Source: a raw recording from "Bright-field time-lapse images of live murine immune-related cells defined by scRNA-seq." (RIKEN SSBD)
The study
The depositors filmed single live mouse cells, then isolated each with an automated cell picker and used single-cell RNA sequencing to assign its type. One set covers three cell lines (T cell, leukemia, hematopoietic progenitor), the other primary blood mononuclear cells.

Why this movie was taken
It is one of many single-cell recordings pairing label-free images with a sequencing-based identity; it was not chosen for any event. This cell was assigned to the leukemia line; the lines were imaged as a mixture (inferred from the file name). Greyscale bright field, Nikon Ti2-E, 20x objective, one focal plane, no fluorescent marker; brightness is optical contrast and depends on focus. 30 frames, 1 min apart, 0 to 29 min, single panel. The 32 x 32 µm crop was enlarged fourfold from 100 x 100 px (0.08 µm per pixel as shown), with one fixed contrast and no averaging or dropped frames. The crop appears re-centred on the cell each frame (inferred), so travel across the dish cannot be read. No treatment or control is recorded; medium, temperature and substrate are unknown.

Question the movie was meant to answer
What do the outline, size and internal texture of this cell look like over 29 min, and do they change?

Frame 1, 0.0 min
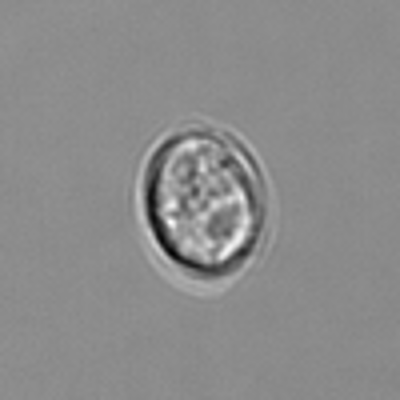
This is a single mouse leukemia cell, typed by sequencing after filming. Blood-lineage cells of this kind generally grow in suspension, each with a large nucleus, a thin layer of cytoplasm packed with mitochondria, vesicles and granules, and a cortex of actin and myosin under the plasma membrane. Cortical tension pulls the cell toward a sphere, while local actin assembly or cortical weakening pushes out ruffles, blebs or a leading edge. With no marker and no treatment, the recording asks how much outline, size and internal texture vary on their own over half an hour.

At the start the cell is compact and appears intact: an oval body roughly 10 by 12 µm with no pseudopod or rounded bleb. Its border is not the same all round. One flank has a thick dark edge, while the other shows a faint double edge, a thin outer line separated from the granular interior by a clear strip. This could be membrane lifted from the cortex, an actin-rich rim that keeps organelles out, or a tilted edge. The mild elongation suggests slight polarity or cortical asymmetry, though one frame cannot tell which. The interior is densely granular, and a smoother, rounded domain about 3 µm across lies near the double-edged flank; this could be a vacuole, a nuclear lobe or a nucleolus, and a single focal plane cannot decide. The nuclear boundary is not distinct, and no condensed chromosome plate or cleavage furrow is evident, so the cell is probably in interphase, although bright field alone cannot prove it.

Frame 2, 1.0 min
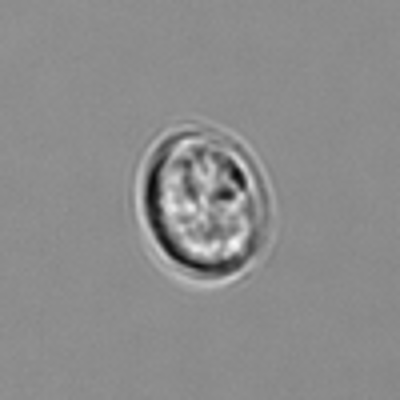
The cell's interior rearranges within a minute while its overall size hardly changes. The oval body turns slightly in the plane of view, by about 4° or a little more, and its double edge persists as a thin outer line just beyond the granules; no pseudopod or rounded bleb forms. The smooth rounded domain near this flank is no longer distinct, and granular texture fills its place. Nearer the opposite pole, on the same flank, two compact, strongly contrasting bodies about 1 to 1.5 µm across now stand out where there was only a small, weaker spot. These could be vesicles, lipid droplets or dense granules.

Motor-driven transport and cytoplasmic stirring can move organelles by micrometres in a minute. However, so much of the texture changed at once that the cell may also have rolled about its long axis, which would bring different organelles into the focal plane without altering the outline; a small focus shift could add to this. The smooth domain's disappearance therefore does not show that a vacuole emptied or fused, and its identity stays open.

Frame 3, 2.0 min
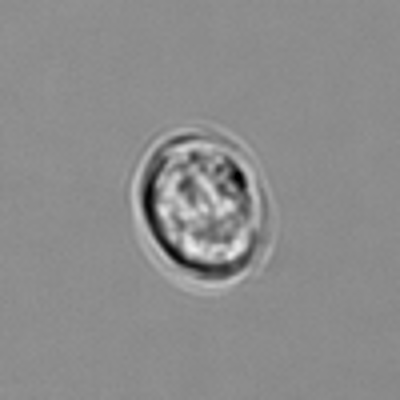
The cell's dense contents stand further back from the outer edge along the flank that carries the cortical body, while its large-scale layout holds. A faint outer arc lies roughly 1.5 µm outside the dark granular margin there, with a clear strip between them, and it meets the main border in a small notch near the far pole. Membrane lifted off the cortex would look like this, and so would a thin actin-rich lamella or a cell edge tilting out of focus.

The dense body stays at the granular margin, the bright granular cluster still fills the far pole, and a grey elongated patch persists near the cell's centre. With these landmarks held, a large roll is unlikely in this interval, although the cell could have rolled in the minute before.

The inner of the two dense bodies is no longer distinct, and several smaller, weaker spots now lie around its former position. An organelle carried a micrometre or so along the optical axis by motor transport or random stirring would fade this way. Merging with its neighbour or breaking up is also possible, but neither was seen, and a slight focus change could contribute.

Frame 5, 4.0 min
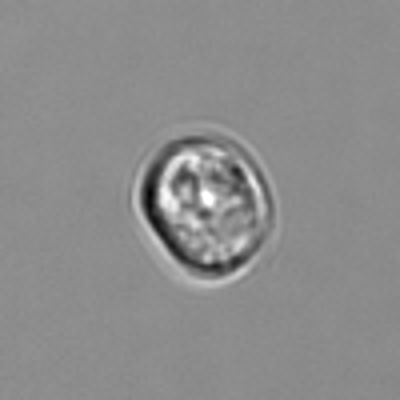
The cell's outer edge becomes firmer along the flank that carries the dense cortical body, and the gap beneath it narrows slightly. At 3 min the faint outer arc still lies well outside the granules and ends in the notch near the far pole. By 4 min the same edge is a stronger dark border with a sharp clear strip about 0.6 µm wide inside it. The edge has not moved outward; it has gained contrast while the dense material beneath it thins.

A lifted membrane rebuilding an actin cortex beneath it would do this. A thin actin-driven lamella, or a cell edge tilting into focus, could look similar, and the change in contrast without outward movement makes focus or tilt a serious alternative.

The dense body, though weaker, stays beneath this flank, so a large roll is unlikely, while the whole cell keeps turning slowly in the plane of view. A compact refractile spot near the centre strengthens, possibly a vesicle or droplet entering focus. The opposite flank looks straighter, and the cell is at its roundest so far.

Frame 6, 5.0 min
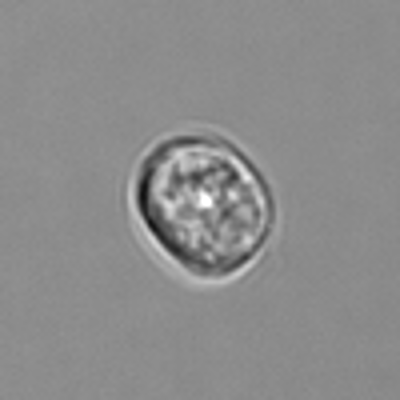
The cell turns in the plane of view: its long axis and its contents both swing by about 8° within this minute, the largest step so far and in the same direction as before. A cell that is held loosely or not at all can be turned by small currents or by weak, shifting contacts with the dish, and nothing here says which.

The flank with the dense body keeps its clear strip, and the border outside it now runs unbroken toward the far pole. A rebuilt cortex beneath a lifted membrane would look like this, and so would a stable actin-rich rim or an edge settling into focus.

Along the opposite flank an organelle-poor grey strip replaces part of the bright granular rim. Cortical actomyosin may be relaxing there, though the turn itself, with slight flattening or tilt, could do the same.

The central refractile body stays put, but it lies close to the axis of the turn, so it says little about this motion. Around it the organelles reshuffle: the curved dark structure near the opposite flank is lost, and a smaller refractile spot appears beside the central one. Generally softer contrast means some of this may be focus.

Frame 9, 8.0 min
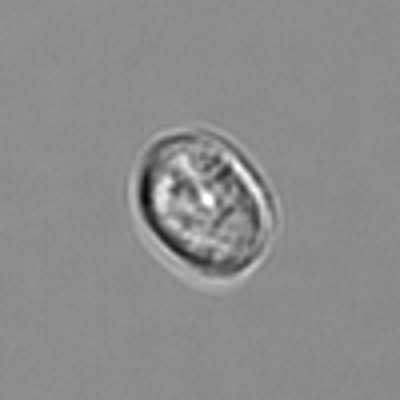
The cell's rim weakens and then opens clearly along the active flank, while the whole body goes on turning slowly, by about 8° more over these three minutes. At 6 min an inner dark arc and a small step mark this flank toward the far pole. By 7 min a single border nearly replaces them, and at 8 min a bright, organelle-poor strip about 0.6 to 0.8 µm wide lies between the outer edge and a sharp inner boundary. The outer edge is well marked along the flank's middle and fades toward the far pole.

Repeated shallow blebbing fits, with fluid lifting the membrane and an actin-rich cortex pulling it back. An organelle-excluding actin layer, a ruffling lamella or a rocking cell edge could look the same, and focus could exaggerate the strip.

The central refractile body persists and neighbouring texture can still be matched from frame to frame, so no large roll is evident. Beside it, a dark rod about 2 µm long becomes clearer and persists from 6 to 8 min; it may be a mitochondrion or a nuclear-envelope fold. Smaller granules keep reshuffling. The grey strip beneath the opposite flank has not lasted, as bright granular texture again lies under part of it.

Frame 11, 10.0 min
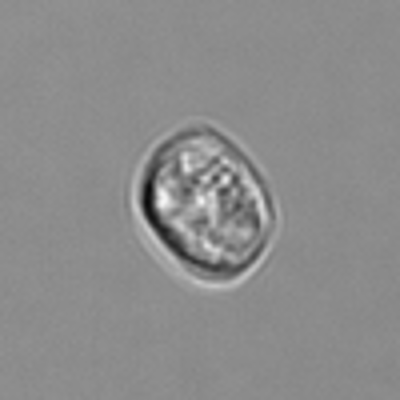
The cell stops turning in its earlier direction and begins to swing back, as its outline becomes more angular. From the start to 9 min its contents turned about 30° one way; in the next minute they turn about 4° in reverse. At 9 min the border fades where the active flank meets one end of the cell. By 10 min a continuous, straighter border has replaced it, and this end now comes to a blunt corner.

The clear strip along the active flank dims but does not close. It is weak and crossed by granules next to the corner, and remains distinct from the flank's middle to a small step near the far pole. Uneven cortical tension would flatten some stretches and leave corners between them, while granules moving into part of the rim would dim it; a tilting cell could look similar.

The central refractile body becomes part of a short bright row at 9 min, then weakens, and the dark rod is lost by 9 min. Its brief visibility fits an organelle leaving focus better than a fixed nuclear fold. A beaded cluster of granules stands out near the active flank at 10 min, and the texture changes more in this minute than in most, so a modest roll is possible.

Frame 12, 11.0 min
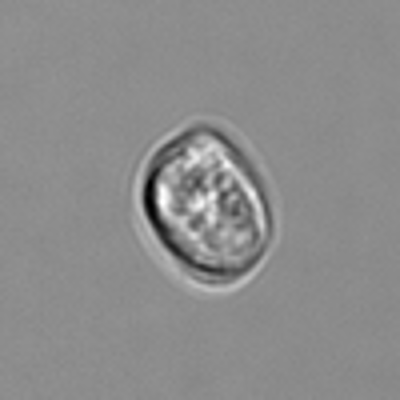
The cell swings back by a further 8° or so and becomes its most tapered so far, as the corner at one end moves out by about 0.3 µm. The small step at 10 min is no longer distinct, and one nearly continuous border now runs along the active flank, lined by a bright strip that reaches from the far pole to the tapered end. The rim has therefore become clearer, not tighter. An organelle-poor actin layer could line this flank, though refraction at a steeper edge would also brighten it.

The blunt corner narrows, and the shoulder on its other side flattens, with a grey, organelle-poor strip between border and granules. Cortical tension is probably uneven around this end. The taper could be early polarity, but no pseudopod has formed.

The beaded cluster breaks up into coarser mottling within the minute, while the central refractile row brightens again. The row's return suggests that its earlier fading was movement through focus rather than loss; organelle stirring or a slight roll could explain both.

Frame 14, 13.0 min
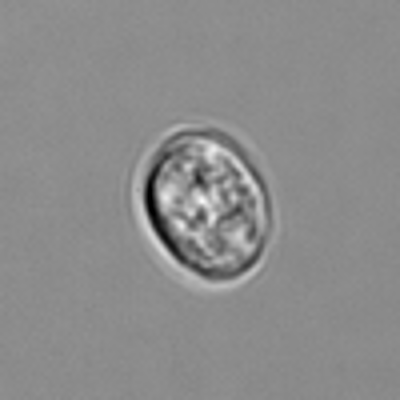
The cell rounds off its tapered end, so the taper I raised at 11 min as possible early polarity did not last. By 12 min the shoulder beside the former corner swells into a smooth arc, with a thin, organelle-poor strip between the outer edge and a darker inner boundary. By 13 min the strip is less distinct, and the cell is a plainer oval, its former corner drawn back by about 0.4 µm.

A brief, shallow bleb fits: membrane lifts where the cortex is weak, then a new actin cortex draws it back. Cortical tension evening out, or a tilting edge, could also explain the rounding. The active flank keeps its clear rim at nearly the same width throughout, so the end reshapes while that rim holds steady.

The central refractile row and the dark spot beside it persist, arguing against a large roll. A dark streak near the active flank appears by 12 min and remains; it could be a mitochondrion or a row of granules.

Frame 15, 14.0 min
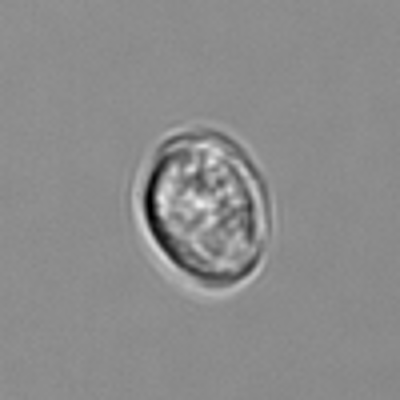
The cell sharpens the boundary between its organelle-filled interior and the clear rim along most of the active flank, while the end that rounded off at 13 min shows a double edge again. The flank's broken inner margin becomes a nearly continuous dark boundary, and the strip outside it, still about 0.6 µm wide, closes at a notch near the far pole. Neither the strip nor the outer edge moves much, so this looks more like organelles lining up against a rim already there than membrane swelling outward.

An actin-rich cortical layer that keeps organelles out could do this. A single bleb fits poorly, because blebs usually retract over 1 to 2 min (PMC4632591) and this rim has stayed open since 8 min; repeated blebs at the same place remain possible. Tilt or defocus could also sharpen the inner boundary, as the interior looks softer.

At the rounded end, a clear strip reopens beneath the shoulder and the border dips slightly, so the cortex there has not settled. The whole cell has swung back to about half of its earlier turn. The central refractile body remains, arguing against a large roll, while the dark spots near it weaken.

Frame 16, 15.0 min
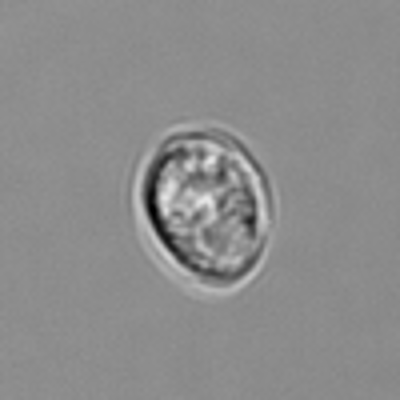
The cell keeps organelles out of its rim for another minute, but the boundary holding them back is uneven. Along the active flank the clear strip persists at similar width. Its dark inner margin breaks up toward the rounded end and thickens into a compact dark patch near the notch. Organelles are probably gathering against an actin-rich layer there and loosening elsewhere. The patch could include the dense cortical body seen early on, but its identity cannot be traced.

At the rounded end, the slight dip is gone: the border flattens over a continuous organelle-poor strip, and a second faint edge splits off where this end meets the active flank. Local membrane lifting followed by cortical tightening fits, as does a thin ruffle or tilted edge.

The central refractile body changes from a spot to a bent bright band, probably neighbouring organelles shifting through focus. Overall size and orientation hold, so this remains local cortical remodelling without a pseudopod or sustained polarity.

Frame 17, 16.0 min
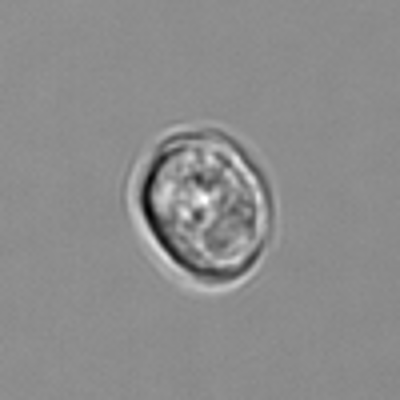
The cell extends the organelle-free rim around its rounded end while its overall size and orientation hold. The strip beneath the shoulder becomes clearer, with a sharper dark inner boundary. The second faint edge of 15 min joins the main border, leaving only a shallow dip where this end meets the active flank. A small membrane lift or ruffle being drawn back into the cortex fits, though a tilting edge could look similar.

Along the active flank the clear strip persists, and a dark streak now lines its inner margin toward the rounded end. The compact patch near the notch weakens, so the gathering of organelles I suggested there was brief or has moved out of focus.

The central bent band returns to a compact refractile spot with dark spots on either side, consistent with local organelle movement. Near the far pole, a smoother grey region becomes better outlined by bright granular material; it could be part of the nucleus or a vacuole, but no membrane identifies it.

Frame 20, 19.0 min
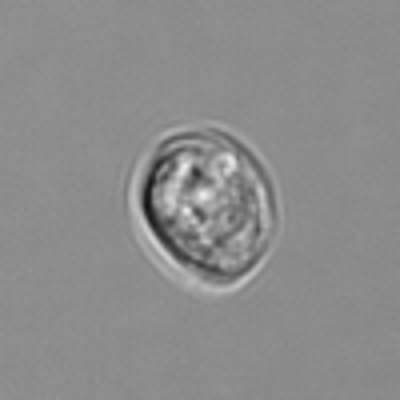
The cell lets organelles back into part of its clear rim while the cortex of the active flank smooths outward. By 17 min, granules occupy the strip toward the rounded end, and the shallow dip there fills into an even curve. The strip persists mainly along the flank's middle and toward the far pole. Loosening of an organelle-excluding actin layer, or relaxing cortical tension, could explain both changes, as could slight tilt. The far pole becomes a blunt corner by 19 min, again without a pseudopod.

Between 18 and 19 min a refractile ring about 1.5 µm across becomes distinct just inside this flank. It may be a vesicle or small vacuole entering focus, or granules aligned in a loop. A macropinosome is possible beside an active edge, but no membrane cup was seen closing.

Granular texture replaces the smoother grey region I outlined at 16 min, weakening its reading as a stable vacuole or nuclear domain. The central refractile body and neighbouring dark spots persist, so a large roll is unlikely.

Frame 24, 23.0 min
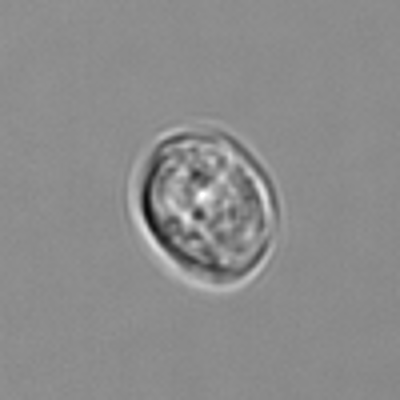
The cell's interior is becoming steadier: from about 21 min its pattern carries over from one minute to the next much better than it did in the first ten minutes, and the body barely turns. Slower stirring fits, as would a cell that has settled on the dish and stopped rocking.

The clear rim at the rounded end fills in while the active flank keeps its own. Granules reach the shoulder's border by 21 min and stay there. The flank's strip is faint from 20 to 22 min and distinct again at 23 min, closing at the familiar notch with no clear change in width. This fits an organelle-excluding cortical layer that loosens in one place and persists in another, though tilt could contribute. The far pole stays angular.

The refractile ring is lost by 20 min, suggesting a vesicle leaving focus or a chance loop of granules; no fusion was seen.

A bright diagonal seam appears beside the central body at 20 min, blurs at 22 min and returns by 23 min. Between it and the active flank lies a finely mottled domain, roughly 5 by 8 µm, with coarser organelles on the other side. An off-centre nucleus is plausible, but no envelope confirms it. The central body and the increasingly compact dark spot beside it argue against a large roll.

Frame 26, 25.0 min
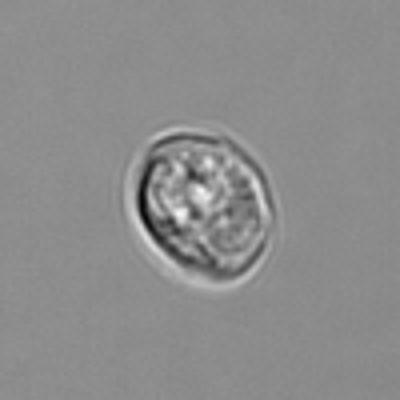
The cell's granules draw back from the edge at the rounded end, reversing the filling-in I described at 23 min. By 24 min a grey, organelle-poor strip begins to show beneath the shoulder, and by 25 min it is wider, with a small offset where this end's border meets the active flank. The outer edge itself does not move outward, so a cortical actin layer pushing organelles back fits better than fresh membrane lifting; tilt could contribute. The active flank keeps its own clear strip and notch, and overall size barely changes.

The mottled domain gains a clearer, convex margin toward the far pole, bordered by a pale band. This modestly strengthens the off-centre nucleus reading, though a rounded cluster of organelles could look similar. Just across the seam, a dark rod about 2 µm long sharpens, perhaps a mitochondrion or aligned granules.

The central refractile body broadens, and another beside it brightens while the adjacent dark spot fades, probably organelles shifting through focus. Their retained arrangement argues against a large roll.

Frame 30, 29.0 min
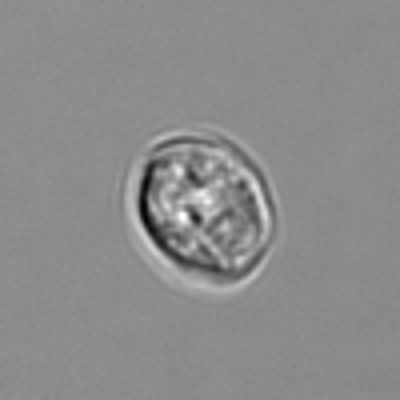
The cell ends the recording with its organelle-free rim still open along the active flank and around the rounded end, and with its interior at its steadiest. Beneath the shoulder, the strip gains a bright inner margin by 26 min and persists. The notch near the far pole softens by 28 to 29 min as the border there becomes slightly more continuous. A stable actin layer excluding organelles fits a rim that lasts this long; tilt remains possible.

The seam becomes a thin, straight band about 3.5 µm long by 28 to 29 min, while the mottled domain's convex margin weakens. The seam could follow a nuclear edge or an organelle row, but my 25 min case for a nucleus is no stronger. The dark spot beside the central body returns, so its earlier fading was not loss.

Across 29 min, the cell keeps its oval shape without a sustained pseudopod or visible division. Its projected area rose by roughly a tenth, mostly in the first 14 min, and its turning and internal reshuffling both slowed. Slight flattening onto the dish would link these changes, but drifting focus could also enlarge the outline.

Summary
A suspended leukemia cell stays near-oval because actomyosin tension resists local protrusion, while transport and stirring keep its organelles moving. This cell kept a compact body of roughly 10 by 12 µm for 29 min. Its contents and long axis turned together in the plane of view, about 30° one way by 9 min and roughly halfway back by 14 min, then part of the first way again before settling from about 23 min. Internal reshuffling slowed too: the texture changed most per minute in the first ten minutes and least in the last ten. One flank shows a faint double edge from the first frame. Its clear rim, about 0.6 µm wide, opened clearly by 8 min and stayed open, weakening at 18 to 22 min. The adjoining end tapered at 11 min and rounded off by 13 min. A single bleb does not fit a rim that lasts over 20 min, since blebs usually retract in 1 to 2 min (PMC4632591); an organelle-excluding actin layer, repeated shallow blebs, or tilt and focus remain. A central refractile body was recognisable for most of the time from about 4 min. I saw no sustained pseudopod or division.

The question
The movie answers this partly. The cell's outline is oval throughout but varies locally: it is roundest at 4 min, most elongated at 11 min and wider again, with some angular stretches, at 29 min. Its projected area rises by roughly a tenth, mostly in the first 14 min, and then holds; slight flattening or a focus change could cause this, and volume cannot be measured from one plane. The interior stays coarsely granular while its pattern changes, quickly at first (0, 5 and 10 min) and little at the end (26 to 29 min). The clear rim is easiest to see at 8, 16 and 29 min. Focus, tilt and slight rolling could contribute, so the mechanism is unresolved. Two other cells of this line send out obvious protrusions over the same time, so this one is quiet, and one untreated cell cannot show what is typical.

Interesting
1. The cell's clear rim recurs mainly on one flank and the adjoining end, yet that side keeps facing the same way in the dish while the contents turn by up to 30°. It may therefore reflect contact with the dish, a current, or uneven optics rather than a pole fixed in the cell; confidence is moderate that the rim does not turn with the contents and low for the cause. Membrane and F-actin reporters with fast z-stacks, plus myosin inhibition and a bead as optical control, would separate these.

2. The cell turns and reshuffles less as its projected area rises and levels off. This could be a cell settling and weakly attaching; confidence is moderate for the changes and low for the link, since focus could also drift. Imaging the contact zone by interference reflection, on adhesive and non-adhesive coatings, would test it.

3. A smooth domain lies between the active flank and the far pole at 0 min, a similar grey region appears there at 16 min, and a mottled domain bounded by a seam occupies this side later. They could be one off-centre nucleus passing through focus; confidence is low, since each looks different. A live DNA dye with z-stacks would test it.

4. The dark spots beside the central refractile body keep roughly their arrangement from 16 to 29 min while other granules reshuffle. This could be an organelle cluster anchored near the centrosome; confidence is moderate for persistence and low for identity. Centrosome, Golgi and lipid-droplet labels, with microtubule depolymerisation, would test it.

